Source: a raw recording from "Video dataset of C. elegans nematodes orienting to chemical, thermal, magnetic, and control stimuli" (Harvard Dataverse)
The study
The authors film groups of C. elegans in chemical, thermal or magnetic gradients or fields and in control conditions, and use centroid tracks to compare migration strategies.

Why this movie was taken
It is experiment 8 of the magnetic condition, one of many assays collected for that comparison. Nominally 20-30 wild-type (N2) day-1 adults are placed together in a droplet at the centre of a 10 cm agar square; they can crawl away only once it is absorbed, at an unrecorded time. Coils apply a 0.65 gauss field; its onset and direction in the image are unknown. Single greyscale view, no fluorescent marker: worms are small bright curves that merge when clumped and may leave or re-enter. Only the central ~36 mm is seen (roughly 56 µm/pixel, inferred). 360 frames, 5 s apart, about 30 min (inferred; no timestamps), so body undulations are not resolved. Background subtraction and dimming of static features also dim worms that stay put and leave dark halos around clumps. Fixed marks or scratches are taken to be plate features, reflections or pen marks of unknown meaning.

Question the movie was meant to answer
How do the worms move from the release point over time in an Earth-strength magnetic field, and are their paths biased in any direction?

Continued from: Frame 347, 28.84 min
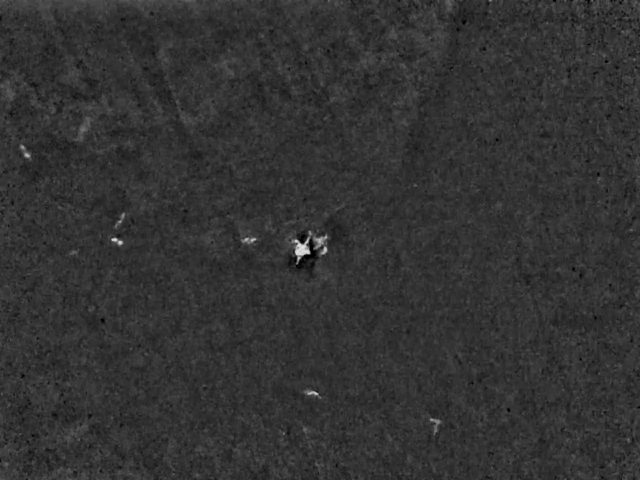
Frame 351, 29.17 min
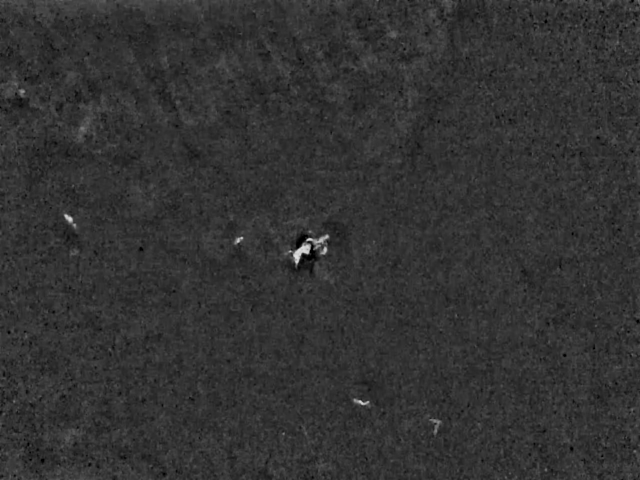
The original lone worm has left dwelling for a sustained forward run: the burst at 28.84 min continued for about 2.9 mm in 20 s, near 140 µm/s, with its body extended and the heading nearly straight. In other work, worms off food shift from local search to longer runs, but this one has relapsed before. It heads almost opposite to the runners across the plate, which weighs against a common bearing.

The two neighbouring runners met at about 28.92 min. Afterwards one bright body, about one adult long, carried on outward at about 145 µm/s and curved; the other is overlapped or lost through dimming. The farthest runner became faint, but probably kept going near 175 µm/s along the edge of view.

The newest departure advanced about 1.3 mm in 10 s, then slipped back about 0.8 mm, probably in a reversal. The aggregated worms extended bodies toward the exit side and regrouped into a slanting strand, with no new departure.

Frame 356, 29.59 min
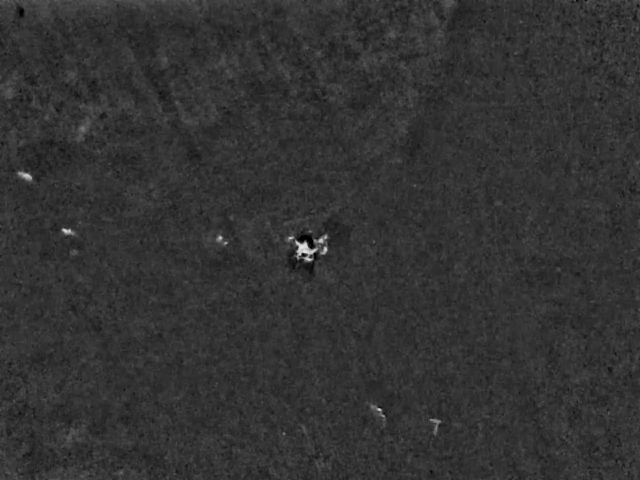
The two runners that met at 28.92 min have separated again, so the missing one had only been overlapping its neighbour. From about 29.25 min one ran outward at roughly 160 µm/s on a gently curving path. The other first slipped back slightly and stalled, probably in a reversal or pause, then set off outward near 130 µm/s after 29.50 min. Their latest headings differ by roughly 30° in the same outward sector, which could reflect bias or simply their shared exit side. The farthest runner faded at the edge of view, probably crawling out.

The newest departure paused until 29.34 min, advanced about 0.9 mm in 5 s, then lingered with a changing posture. The original lone worm nearly stalled for 10 s and then gained only about 1 mm, so calling its run sustained was premature, although it still heads away from the others.

At the group, bodies opened into loops and a short one now lies almost free on the exit side, but nobody clearly left.

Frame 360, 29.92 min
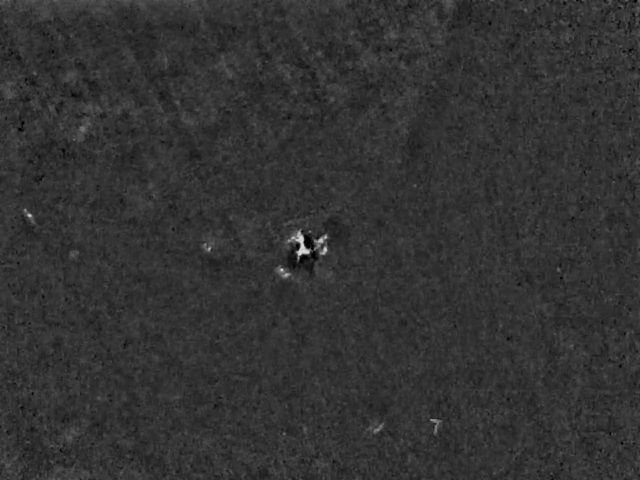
The group is still releasing worms as the recording ends. A body stretched from the clump by 29.67 min, held by a thin link until 29.84 min, and then came free about 2 mm from the group's centre. It left obliquely, roughly 50° from the usual exit direction, which again broadens the exit arc. The almost-free body I noted at 29.59 min instead rejoined a strand.

The leading runner crawled out of view near 145 µm/s. Its companion followed the same outward sector at about 120 µm/s, bending as it went. The newest departure advanced about 1 mm, then paused after 29.75 min. The original lone worm gained under 1 mm as its body swung through nearly a right angle, so its run has lapsed into reorientation.

Overall, early retention followed by one-sided exits, then individual run-and-turn steering, explains these paths. The outward skew is real, but without the field direction or a control, release geometry remains as good an explanation as magnetic bias.

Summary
Crawling C. elegans alternate forward runs with pauses, reversals and turns, and that mix largely sets how far each animal gets. For the first 19 min most of these adults stayed together at the release site, extending and withdrawing bodies, probably held by residual liquid and contact. One came clear near 5.3 min but rejoined within about a minute. One lone worm, out within the first half minute, mostly searched locally: it backed up at 2.5 min, left view at about 7.4 min and probably re-entered at 7.75 min, looped between 10.75 and 12.5 min, and its apparent relocations (18.25, 29.17 min) lapsed.

Two worms escaped from one side at about 19.2 to 19.5 min and ran at roughly 140 to 200 µm/s, briefly over 230 µm/s. The group loosened reversibly at 23.34 min. More worms then left, mostly on that side, singly or in close succession, over a broader front from 27.34 min. They ran at roughly 100 to 200 µm/s, broken by backward slips and turns that probably reflect reversals and reorientation, which the sampling cannot resolve. At 29.92 min several animals were still aggregated and one had just come free.

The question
The movie answers this partly. It shows how the worms move: long retention, staggered exits, then individual run-and-turn paths (18.25, 25.75, 27.67 and 29.92 min). Exits are clearly skewed toward one side, and headings briefly agreed at 26.75 min and, for four of five runners, at 27.67 min. However, those agreements lasted seconds, runners turned or parted by 27.34, 28.34 and 28.84 min, and the lone worm went a different way.

Whether the field biases the paths is not answered. The field direction and onset are unknown, the worms share a starting edge, and few tracks are long. Two no-field recordings of the same assay also show clumps that stay together for minutes before releasing worms, and in one of them positions near the release site were skewed toward a similar side, though less strongly. Neither retention nor skew by itself therefore points to the field. In other work, single worms off food often travel directionally over tens of minutes without an external cue [PMC3818405].

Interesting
First, exits clustered late, and some worms left close together (19.2 to 19.5, 26.42 to 26.67 min). A gap in the liquid, contact between worms, or following a wet track could link them. I am fairly sure of the clustering and unsure of its cause, since late release also occurred without a field. Imaging the liquid film, and comparing single with grouped worms in equal droplets, would test this.

Second, the lone worm mostly dwelled while late leavers ran fast and far. This could reflect stable individual differences, injury, or time since food. I am confident of the contrast, but it rests on one animal, which could itself crawl above 100 µm/s in short runs. Tracking identified worms released singly at known times off food would separate these causes.

Third, some paths turned repeatedly in one sense: the lone worm's loop near 12 min and loops by two runners between 27.7 and 28.34 min, all in the same sense as viewed. A dorsal or ventral steering bias is possible, but chance is too, and my confidence is low. Filming at several frames per second, with the vulva visible to tell the sides apart, and repeating without a field would test it.

